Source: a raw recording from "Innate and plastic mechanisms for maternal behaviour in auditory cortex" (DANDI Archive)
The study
The authors image calcium in excitatory or inhibitory neurons of the auditory cortex of female mice while playing tones, pup distress calls or calls morphed to be faster or slower. They ask how much cortical sensitivity to pup calls is innate, and how experience with pups and oxytocin shape it. 'Prototypical' calls have the most common interval between syllables.

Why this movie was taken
It is one of many recordings following the same females from pup-naive baseline through co-housing with a mother and litter, with retrieval tested every 12 h. This virgin (C57BL/6) was imaged in vivo 24 h before she first retrieved pups. The session name lists calls j1a and j3a (non-prototypical) and j8a (prototypical); sound times are not stored. One grey two-photon panel shows inhibitory neurons with a calcium indicator (type not recorded); a cell brightens as calcium rises with firing. The clip is 59.14 s, 232 frames at about 3.9 per second, cut from raw frames 926-1159 of 1220. It is a 3-frame (0.8 s) running mean, lightly smoothed, at fixed contrast, without motion or bleaching correction. Scale and orientation are unknown. The excerpt was not chosen for its content and may be uneventful.

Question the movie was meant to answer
Do inhibitory neurons in this field change brightness during the period of call playback, and if so which cells, when, and how alike?

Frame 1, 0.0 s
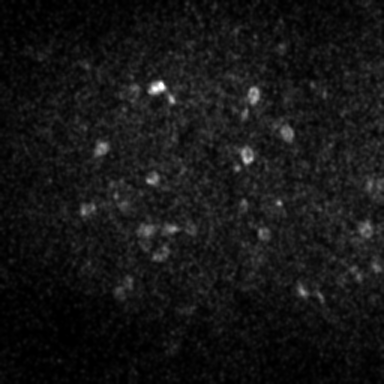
These are inhibitory interneurons in the auditory cortex of a living virgin mouse, a sparse minority of cortical cells that release GABA onto excitatory neurons and onto one another. Sound reaches them through thalamic and local excitatory synapses. When they spike, voltage-gated channels admit calcium, which binds the indicator and brightens the cell, then is cleared over roughly a second or so. In other work on auditory cortex, such inhibition limits how long and how precisely excitatory cells follow successive syllables. The recording asks whether these cells respond around pup calls with a prototypical (j8a) or altered (j1a, j3a) rhythm, a day before this female first retrieves.

About two dozen labelled somata lie scattered through dim neuropil, as expected when only inhibitory cells carry the indicator. Several are rings around a dark centre, so the indicator fills cytoplasm and is largely kept out of the nucleus, which suggests healthy cells. One soma far outshines the rest, and a short bright segment beside it is probably its dendrite. That cell may be firing now, or may simply express more indicator or have high resting calcium; one frame cannot separate these. Most others sit at moderate or low brightness, giving a baseline. Without sound times, later changes can be dated but not assigned to a call.

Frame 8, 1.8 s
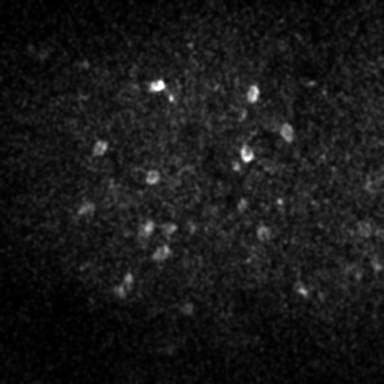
Two inhibitory neurons may be entering a modest calcium rise, but the brain has also moved slightly, so firing is only one explanation. The two ring-shaped somata to the right of the brightest cell hold steady for about half a second, then brighten from about 1.0 s and stay up, as a short run of spikes would produce when calcium enters faster than it is cleared.

Against this, their rims brighten unevenly, strongest along one side. Over the same interval, a soma near the right edge and a thin process beside the lower-right cell fade, several lower-left somata change outline, and a faint soma appears below them. Cells across the field shift together by about one and a half image pixels, so breathing or body movement probably carried a slightly different depth into the focal plane. The diffuse signal between cells also climbs by about a tenth across most of the field. Calcium entering many fine neurites could do this, but with the shift it remains ambiguous. The brightest cell shows no clear transient, though it may be too near saturation to show one.

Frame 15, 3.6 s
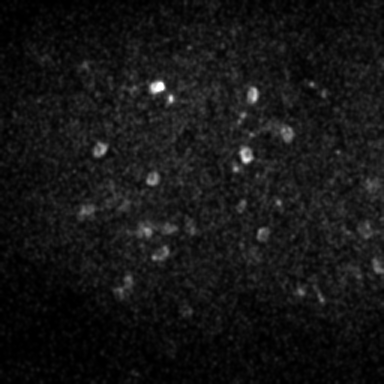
The tissue appears to be settling back toward its earlier depth, which weakens the case for firing in the two ring-shaped interneurons. By 3.6 s both are dimmer than a moment before, the upper more than the lower, and their rims become more even, as clearance of calcium after a few spikes could produce. But between 2.8 and 3.6 s cells across the field shift back together, the soma near the right edge and the thin process beside the lower-right cell return, and the faint soma below the lower-left group fades. Calcium clearance would not make such structures swap places in the focal plane, so movement probably explains much of the earlier brightening, though a small transient could be mixed in.

A faint curved process also comes into view beside the interneuron to the right of these two cells, probably one of its dendrites; its appearance fits a depth change better than a dendritic calcium signal. The diffuse neuropil signal falls, rises again by about a tenth near 3.1 s and falls back, a brief change many neurites could share, but too small and too close to the movement to call calcium. The brightest cell stays high, so its sustained brightness still cannot be read as firing.

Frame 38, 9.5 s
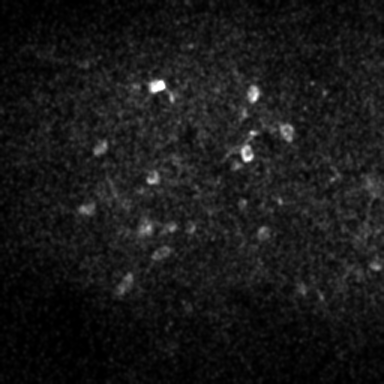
The interneurons' fine processes brighten together at the end of a quiet spell. Until about 8.9 s the diffuse signal between cells stays low. The upper ring-shaped interneuron climbs by about half between 5 and 8.4 s, but the tissue is also sliding by about one pixel, so that rise is ambiguous. Between 8.9 and 9.5 s the neuropil then brightens by about a fifth across nearly the whole field. Calcium entering many dendrites and axons during common input is a good explanation, because cells scarcely shift in these moments.

The lower ring-shaped interneuron brightens around its rim at the same time, the brightest cell and the interneuron on the right also rise, and a thin process, probably a dendrite, appears running obliquely past the lower ring cell. A burst of spikes or synaptic drive could raise calcium in these somata and dendrites together. A pure depth change without sideways shift remains possible, since the lower-right cell and its process are fainter and thin neurites emerge near the right edge and at left. Whether the rim decays while the process stays visible would help separate firing from focus.

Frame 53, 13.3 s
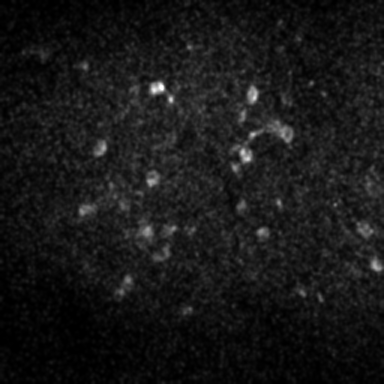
Diffuse calcium in the interneurons' neurites probably rises twice, near 9.7 and 12.3 s, before the tissue jumps to another depth. Each time the neuropil brightens by about a fifth over most of the field and stays up for a second or two. Cells hold their positions to within a fraction of a pixel until about 12.5 s, which favours common synaptic input or spiking over movement.

The lower ring-shaped interneuron peaks with the first rise, then dims while the thin process beside it persists and is brightest at 12.3 s, with the second. Soma and process thus part ways. The process runs in a continuous arc toward the interneuron on the right, so it is probably that cell's dendrite passing by, and its brightening with the neuropil could be dendritic calcium, although a slow depth drift may help to bring it into view.

From about 12.8 s the whole field slides by more than a pixel. A ring-like soma appears above the right-edge cell, faint somata emerge at lower centre and upper left, and the brightest interneuron dims and shows two lobes. This end of the interval is a new optical section, although the right-edge soma had begun to brighten before it.

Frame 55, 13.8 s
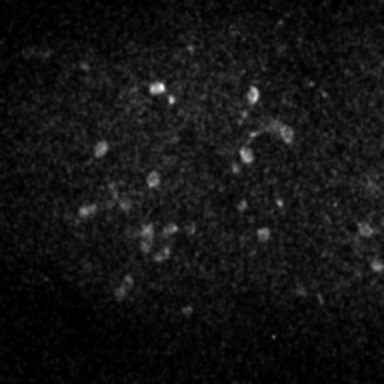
The tissue is still moving through the focal plane, and no interneuron shows a convincing calcium transient in this half second. In the lower-left group, a second soma-like profile emerges directly below one interneuron as that cell's bright core fades. The pair below them dims and the soma at the right edge weakens, while cells across much of the field reach their largest shift. Spiking could brighten one cell, and calcium clearance could dim others, but the changes in outline fit a new optical section better. The diffuse neuropil signal also drops by nearly a fifth; clearance after the 12.3 s rise may contribute, but here it cannot be separated from the changing depth.

The two ring-shaped interneurons show the same ambiguity. The upper one's rim sharpens into a crescent and the process below it breaks into faint spots, while the lower one's dark nuclear centre becomes less distinct and a faint structure beside it disappears. The arching process still joins the interneuron to the right, which supports its being that cell's dendrite. The brightest cell stays bright and two-lobed, without a clear transient.

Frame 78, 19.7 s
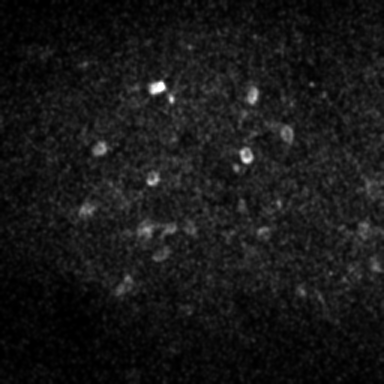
The focal plane probably passes nearer the middle of several interneurons now, though a slow calcium rise in a few cells cannot be excluded. The lower ring-shaped interneuron regains a clear dark nucleus and a brighter rim by 15.9 s and largely keeps them, with a brief dip near 18.7 s. The smaller ring-like cell in the middle of the field also shows its nucleus more clearly, then brightens along its lower rim from about 17.7 s. A section through mid-soma would reveal this nuclear exclusion, whereas spiking alone would mainly brighten the cytoplasm.

Other structures go the opposite way: the second profile in the lower-left group is lost early, and the arching dendrite, still visible at 17.7 s, has nearly faded by 19.7 s along with the lower-right soma. The brightest interneuron loses its two-lobed look and returns to near saturation from about 16.9 s, while its dendrite changes little. Firing could contribute there. The diffuse neuropil signal stays low for about five seconds, so there is no sign of common input until about 19.5 s, when it starts to climb across the field.

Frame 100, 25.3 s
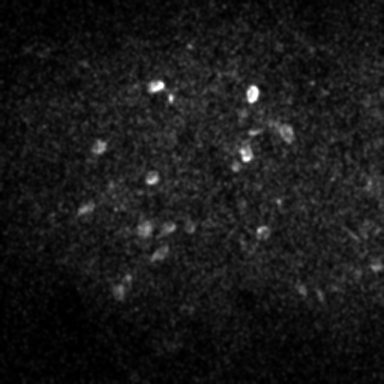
The upper ring-shaped interneuron now gives the best candidate so far for a real calcium rise. It brightens from about 21.5 s and has doubled by 25.3 s, approaching saturation, while keeping much the same outline with a darker nucleus still discernible inside its rim. Repeated spiking that admits calcium faster than the cell clears it would produce such a climb over several seconds. The lower ring cell follows another course: it peaks near 20.5 s, dips until about 23.5 s while the upper cell climbs, then starts to recover. The upper cell's climb therefore suggests largely private input or spontaneous firing.

The neuropil shows a common event as well. Its diffuse signal rises by about a fifth across the field to 20.5 s, as the lower ring cell peaks, then falls back and rises again toward 25.3 s. Calcium in many neurites during shared input probably contributes.

Movement remains a competing explanation. Cells slide by about one pixel before 23.6 s and the arching dendrite gradually returns to view. Yet the upper cell keeps brightening after the tissue steadies, which favours calcium. A decay while the dendrite stays in view would strengthen this.

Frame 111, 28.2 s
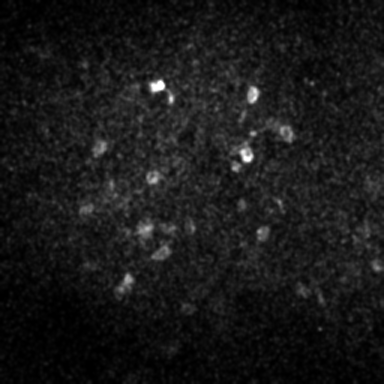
The upper ring-shaped interneuron loses about half of its calcium signal, peaking near 25.6 s and already falling by 26.1 s, with its nucleus clearer by 28.2 s. Falling calcium after firing slows would produce such a decline, so the rise and fall are probably one transient lasting several seconds. Cells hold their positions to within a fraction of a pixel, and the arching dendrite is in view at both ends of the decline, so a return to an earlier depth does not explain the dimming well.

The lower ring cell has its own shorter peak at 26.1 s, dips near 27.4 s and fills in again by 28.2 s. The strongest new event is in the lowest-left pair: the upper soma more than doubles in brightness between about 25.3 and 28.2 s, and the oblong soma above it also brightens late. With the tissue steady, firing is a good explanation. The diffuse neuropil signal peaks near 25.6 s, falls, and rises again by 28.2 s, now mainly on the side of the field where these cells lie, as local shared input would produce.

Other changes are small and mixed. A thin link now joins the brightest interneuron to its adjacent segment, strengthening its identification as a dendrite.

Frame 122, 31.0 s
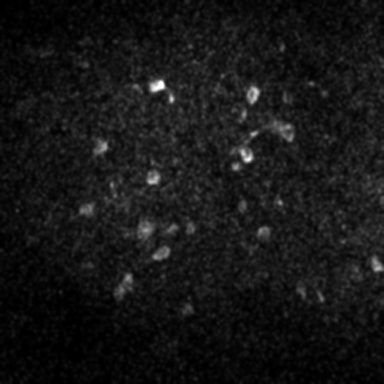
The upper ring-shaped interneuron, after a brief partial recovery near 28.7 s, keeps dimming and by 31.0 s shows a clear dark nucleus inside a thinner rim, so its brightness has risen and fallen over about ten seconds. The arching dendrite stays in view and cells barely shift while it dims. Calcium clearance after a long spell of spiking therefore explains the decline better than movement, though a tilted section could contribute. The lower ring cell also dims.

Two groups of interneurons go opposite ways. The lowest-left pair and the oblong soma above it peak near 28.4-28.9 s, together with the neuropil on that side, then fade over about a second or two, as a shared calcium transient would. The right-edge soma instead begins to brighten from about 29 s and roughly doubles by 30.2 s, with a further rise at the end. No neighbouring ring-like soma comes into view with it, so firing is a reasonable explanation.

One lower-left interneuron's core brightens at 29.7-30.0 s, then becomes diffuse by 30.5 s. A short burst could do this, yet the arching dendrite breaks up and rejoins around then, so a small reversible depth change is as likely. The brightest interneuron and its dendrite weaken slightly.

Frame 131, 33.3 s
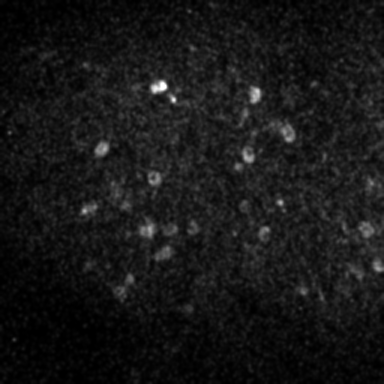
The right-edge interneuron reaches the peak of a strong brightening just before the tissue moves to another depth, one resembling that after 13 s. The soma climbs to more than three times its usual brightness at 31.7 s while cells are still steady, then falls by more than half within two seconds. Spiking followed by calcium clearance would fit this course, although the movement overlaps the fall and part of the final rise.

From about 32.0 s the whole field slides by nearly two pixels. A soma emerges above the right-edge cell and becomes a ring, the arching dendrite thins and is nearly lost by 33.3 s, and the brightest interneuron ends two-lobed again. The same combination followed the movement near 13 s, which favours a repeatable excursion in depth.

Nuclei become clearer in the mid-field ring cell, the right-hand interneuron and two small lower-left somata, but less distinct in the upper ring cell, as a new section through cells at different depths would produce. The lower ring cell dims by almost half after 31.5 s; calcium clearance could contribute, but its dimming accompanies the refocusing. One lower-left interneuron's core brightens briefly around 31.7-32.5 s, too ambiguous to call firing. The neuropil shows only a weak rise near 31.5 s.

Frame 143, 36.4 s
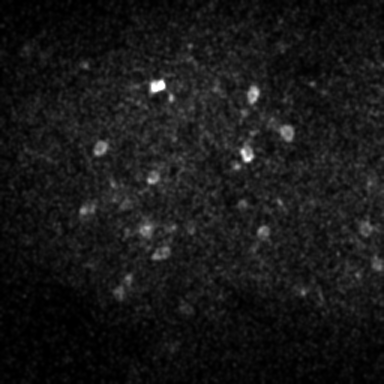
The lower ring-shaped interneuron may fire in two short runs here, each with a small rise in the surrounding neuropil, but depth movement could also account for part of the change. Its rim brightens by 33.8 s, eases by about 35 s, fills in at 35.8 s, then returns brighter around a dark nucleus at 36.4 s. The diffuse neuropil signal rises by roughly a tenth at 33.8 s and again at 36.4 s over most of the field, and the brightest cell climbs with the second rise. Common input to many neurites could produce this pairing. Yet the field also shifts by a pixel or more before both rises, and the upper ring cell sharpens at 36.4 s after a softer moment, so part of the recovery is probably refocusing.

The mid-field ring cell loses its upper rim from 34.8 s and keeps mainly its lower part, two small lower-left somata fade early, and a bright spot lengthens into a thin process, probably a neurite crossing the plane. The brightest interneuron loses its two lobes by 33.8 s while the ring-like soma near the right edge persists, weakening the earlier pairing as evidence for a repeated depth; changing calcium in that cell remains possible.

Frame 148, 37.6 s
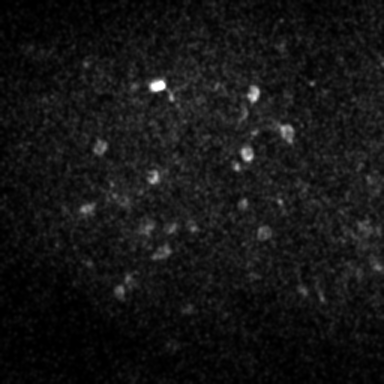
The interneurons and their neuropil dim together as the possible shared event at 36.4 s ends, while the cortex probably shifts slightly in depth again. The diffuse signal between cells falls by about a seventh over the interval. The lower ring cell stays bright to about 37.1 s, then dims to a more even rim, and the leftmost ring-like soma peaks near 36.9 s and fades. Calcium clearance after a short run of spikes and common input could do this, although a new section would also dim some cells.

Refocusing is clear in other structures. From about 37.1 s a curved process appears below the upper ring-shaped interneuron, the link between the brightest soma and its dendrite returns, and by 37.6 s the right-hand interneuron's arching dendrite is clearer. The ring-like soma near the right edge becomes diffuse, and the lower-left interneuron's bright core fades by 36.9 s as two small somata beside it become more distinct. Separate neurites appearing while somata blur or fade fits a new section better than synchronized firing, so the possible firing at 36.4 s remains unconfirmed. The mid-field ring cell brightens modestly from 37.4 s, yet its rim opens into a crescent, so focus could again contribute.

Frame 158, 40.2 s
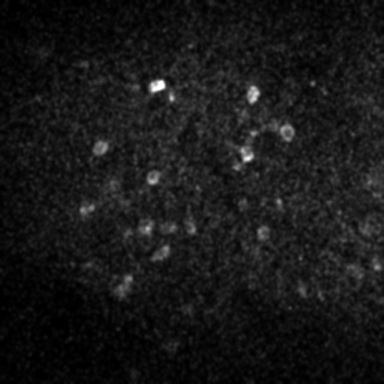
The interneurons are probably being sectioned at a new depth again, this time nearer the middle of several somata, without convincing firing in any one of them. The field shifts by about a pixel and returns between 38 and 40 s. The right-hand interneuron blurs around 38.9-39.4 s, then becomes a clean ring around a dark nucleus by 40.2 s, as its arching dendrite strengthens. The mid-field ring cell's crescent closes into a dimmer, even ring, so its slight brightening at 37.4 s was probably focus. The curved process below the upper ring cell and the link from the brightest soma to its dendrite both fade.

One lower-left interneuron widens at 39.4-39.7 s into a faint ring around a bright central spot, then looks compact again by 40.2 s. Spiking should brighten the cytoplasmic rim, so the spot may be an overlapping process or internal indicator, making its earlier core flashes weaker candidates for bursts.

The lower ring cell stays bright to 38.9 s, then its rim becomes patchy and a faint neurite emerges beside it, so some calcium clearance is possible. By 40.2 s the diffuse neuropil signal is climbing by about a seventh over most of the field and two small lower-left somata brighten, which may mark the start of another shared input.

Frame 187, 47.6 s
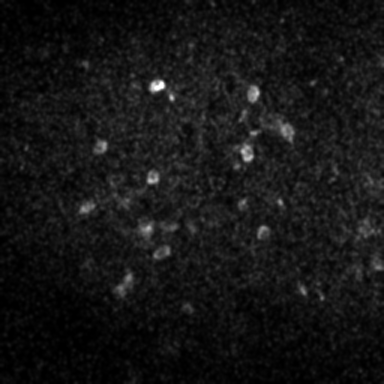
Several interneurons share a modest calcium rise at the start of these seven seconds. The neuropil signal peaks near 40.5 s across most of the field, and within about a second the upper soma of the lowest-left pair brightens by about two-thirds while the oblong soma above it and a small lower-left soma also peak. The first two had peaked together near 28-29 s as well, so they probably receive common input or lie close enough to be driven together. They fade over the next two to three seconds, and the neuropil stays near baseline until a small rise near 46.9 s.

The small ring-shaped interneuron well below the lower ring cell is a weaker candidate: its nucleus fills in by 44.0 s, its upper rim is brighter at 45.1-46.3 s, and by 47.6 s it has dimmed to a crescent, which a tilted section could also produce.

Depth movement explains much of the rest, including a shift of more than a pixel near 46 s. The right-hand interneuron gradually loses its clean ring and gains a short tail, while a hazy patch, probably its thick proximal dendrite slightly out of focus, widens beside it. The lower ring cell regains a complete rim, so its patchiness at 40.2 s was probably focus. The brightest cell stays near saturation.

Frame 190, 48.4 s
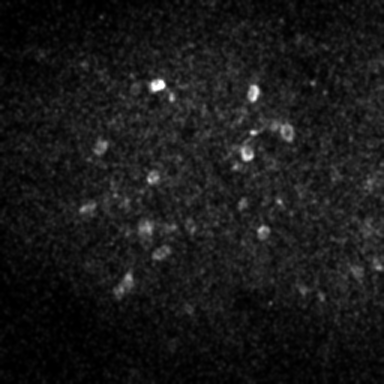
Many interneurons brighten together within less than a second, which suggests a shared calcium rise. The diffuse neuropil signal climbs by nearly a fifth over most of the field between 47.9 and 48.4 s. At the same time the upper ring-shaped interneuron gains more than a third, first along one side of its rim and then all around. The upper soma of the lowest-left pair, the small ring cell below and the brightest cell rise too, and the bright spot on the arching dendrite gains more than half. Common synaptic input that makes some cells spike and raises calcium in their neurites would produce this. Not all take part: the mid-field ring and the leftmost soma do not rise.

Cells barely shift sideways, but a depth change still contributes. By 48.1 s the right-hand interneuron has lost its tail and shows a dark nucleus again, becoming a clean ring by 48.4 s, and the haze beside it shrinks to a compact spot in line with the arching process, supporting its identity as an out-of-focus proximal dendrite. The upper ring cell's nucleus sharpens as well, and the lower ring cell thins along its upper rim while its lower rim stays bright. Focus may therefore exaggerate the rise in individual cells.

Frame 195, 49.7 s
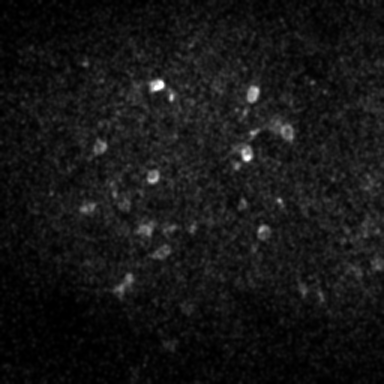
The interneurons and their neuropil lose the brightness they shared at 48.4 s, at about the pace expected for calcium clearance. Over 1.3 s the diffuse signal falls back to its earlier level, and the upper ring-shaped interneuron, the upper soma of the lowest-left pair and the spot on the arching dendrite dim with it. The field hardly shifts, so the common decline supports a brief shared calcium event.

Focus still changes somewhat. The upper ring cell's rim is bright around a dark nucleus until about 48.9 s, then dims through 49.7 s as the nucleus becomes less distinct. Clearance would not by itself blur the nuclear boundary, so a section moving away from mid-soma probably contributes.

The right-hand interneuron's arching dendrite becomes nearly continuous by 48.9-49.4 s, while the haze beside the soma forms a tapering wedge joined to it, strengthening its identity as the proximal dendrite. The bright spot on the arch fades meanwhile, which local calcium clearance could explain. The lower ring cell changes little, and the mid-field ring brightens along its lower rim from 49.2 s, a possible small calcium rise of its own, so the somata do not all follow the neuropil.

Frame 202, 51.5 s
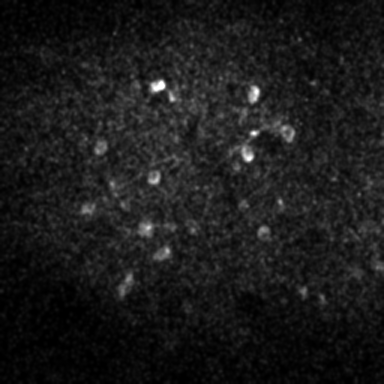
The inhibitory network now shows its strongest shared calcium rise so far, mainly in the neuropil. Diffuse signal between cells climbs from about 50.7 s and jumps between 51.2 and 51.5 s to about a third above its level at 50 s. It is broadest around the mid-field ring cell and upward, and weaker on the far side of the ring-shaped pair. Fine neurites appear, and unlabelled spaces, perhaps vessels or cell bodies, stand out darker. Calcium entering many dendrites and axons during common input could do this, with too few spikes to brighten every soma. In other brain areas, neuropil of labelled interneurons has been found to reflect their collective spiking (PMC6338468).

The spot on the arching dendrite brightens with it, two lower-left somata rise late and the upper ring cell brightens along one side from about 50.7 s, while the mid-field ring changes little and the small ring cell below dims.

Depth movement is a weaker rival. The right-hand interneuron blurs at 49.9-50.2 s and becomes a clean ring from 50.7 s, and cells shift by less than a pixel before 51.2 s. But the steepest rise comes while the field is nearly still, which favours calcium.

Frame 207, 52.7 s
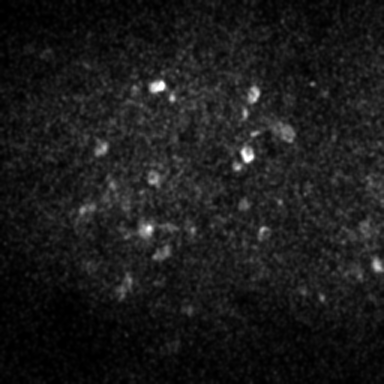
The shared calcium rise in the neuropil peaks at 51.7 s, about two-fifths above its usual level, and begins to decline before the cortex moves. It falls to a plateau by 52.2 s and is still about a quarter above baseline at 52.7 s, a pace that calcium clearance from many fine neurites could match. Cells hold their places until about 52.3 s, so neither the rise nor its peak is explained by the movement that follows.

The lower ring cell is the best somatic candidate: its rim brightens from about 51.7 s and has gained more than a third by 52.7 s, shortly after the neuropil. A burst of spikes during the common input could do this, although its nucleus sharpens too, as a mid-soma section would show. The mid-field ring and the upper ring cell dim meanwhile, so the somata share no single direction.

From about 52.3 s the depth changes. The right-hand interneuron loses its clean ring and blurs into its proximal dendrite while the small ring cell below becomes a crescent, the same pairing seen at 47.6 s. A small soma beside the lower ring cell and a process below the upper one emerge, and the right-edge soma brightens strongly, at least partly by refocusing.

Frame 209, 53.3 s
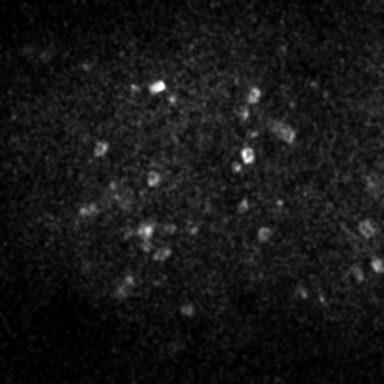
The cortex completes a quick move to a new depth, and the shared neuropil signal collapses during it. The diffuse brightness drops by about a fifth in half a second; clearance from fine neurites probably contributes, but the movement of about a pixel makes this part of the decline uninterpretable by itself. The small ring cell below closes from a crescent into a dim, even ring by 53.0 s, and the soma above the right-edge cell becomes a clear ring with a thin process beside it. A lower-centre soma strengthens, while the arching dendrite shrinks to a faint remnant. A ring near the right edge also appeared as that dendrite was lost at 33.3 s, which supports a partly repeated depth. However, the right-hand interneuron stays blurred into its proximal dendrite, so the match is incomplete.

The lower ring cell has passed its peak: its rim thins and dims by about a tenth as the nucleus becomes clearer. Calcium clearance after a burst would start this way, yet refocusing could too. The right-edge soma peaks near 53.0 s and then weakens, much as it did after 31.7 s when the tissue also moved, and the upper ring cell dims.

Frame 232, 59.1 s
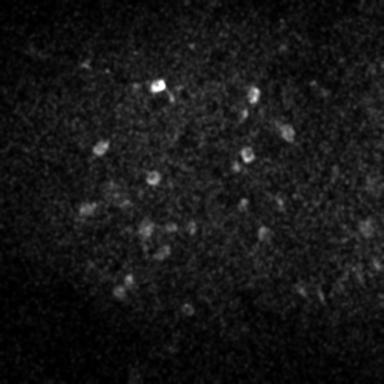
The lower ring-shaped interneuron gives the clearest trend as the recording ends: its calcium signal decays, and no new shared response appears. Its rim falls steeply until about 54.8 s, then more slowly to a low near 57.6 s, with a slight recovery by 59.1 s and its nucleus still discernible. The fast part fits calcium clearance after the firing suggested at 52.2-52.7 s; the slow part may be residual spiking dying away or depth drift. The neuropil stays flat and low, so common input to the labelled cells was probably weak.

Depth drift accounts for much of the rest. The right-edge soma fades as the ring above it becomes diffuse, the lowest-left pair separates into two somata, and the lower-centre soma becomes a small ring. By 59.1 s, the brightest cell's dendrite is again joined to its soma. The mid-field ring blurs at 54.3 s, then ends brighter and more complete, while the interneuron to its upper left fills in; either could include a small calcium rise.

Across the minute, brief neuropil rises recur over most of the field while somata join them only in part. Without motion correction and sound times, a call response is neither shown nor excluded.

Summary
Inhibitory interneurons receive thalamic and local excitation and release GABA onto excitatory cells and each other. Their spikes admit calcium that the indicator reports, so brightness should follow recent firing. Here about two dozen labelled somata, several with dark nuclei, stay recognisable throughout.

The commonest event is shared. The diffuse signal from their fine neurites rises by roughly 10-25% over most of the field for one to two seconds, about ten times at irregular intervals, including near 9.7, 12.3, 20.5, 25.6, 28.4, 36.4, 40.5 and 48.4 s. The largest, near 51.7 s, reaches about 40%. Several of these occur while cells barely shift. Some somata tend to rise with the neuropil, notably the lower ring cell, the brightest cell and the lowest-left group; others do not.

Individual cells add their own changes. The upper ring cell doubles between about 21.5 and 25.6 s and fades by 31 s. The lowest-left pair's upper soma peaks near 28.4 and 41.2 s, the right-edge soma at 31.7 s, and the lower ring cell at 52.7 s, decaying until about 57.6 s.

Depth movement also contributes: quick jumps near 13, 32 and 53 s bring a ring-like soma into view at the right edge and remove the arching dendrite.

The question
Individual interneurons do change brightness, but only partly alike. The best somatic candidate is the upper ring cell at 21.5-31.0 s: most of its rise and fall came while the tissue was steady, and it dimmed while the arching dendrite stayed in view. The lowest-left group at 28-29 s is next. The lower ring cell's rises at 36.4 and 52.7 s and the right-edge soma's at 31.7 s overlap movement more and are weaker. Brief neuropil rises suggest repeated common input to many labelled cells, with the rise at 48.4 s shared by several somata. Without sound times, none of this can be tied to j1a, j3a or j8a, and similar neuropil rises occur in another recording of this mouse during tones. A call response, or a rhythm preference, is neither shown nor excluded.

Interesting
1. The upper ring cell's rise and fall lasts about ten seconds, while the lower ring cell shows only shorter peaks. It could mean sustained firing from private input or a change in arousal. Confidence is moderate that it is calcium, low about its cause. Simultaneous multi-plane imaging with a calcium-independent reference label, plus pupil tracking, would test it.

2. Neuropil rises recur across the field, and the bright spot on the right-hand interneuron's arching dendrite tends to brighten with them, most clearly at 12.3, 48.4 and 51.7 s. This could be common synaptic input, sound-evoked or spontaneous. Confidence is moderate for shared calcium, very low for a link to calls. Aligning these rises with sound times, and fast volumetric imaging of the dendrite, would test it.

3. The three jumps in depth come about 19-21 s apart, and the right-edge soma brightens around each one. Body movement, a regular stimulus schedule or arousal could link them, and refocusing could explain part of the brightening. Confidence is moderate for recurring depths, very low for a sound link, since three events cannot establish a rhythm. Axial motion can itself mimic activity in small structures (PMC7318612), so sound times, body video and a reference stack are needed.

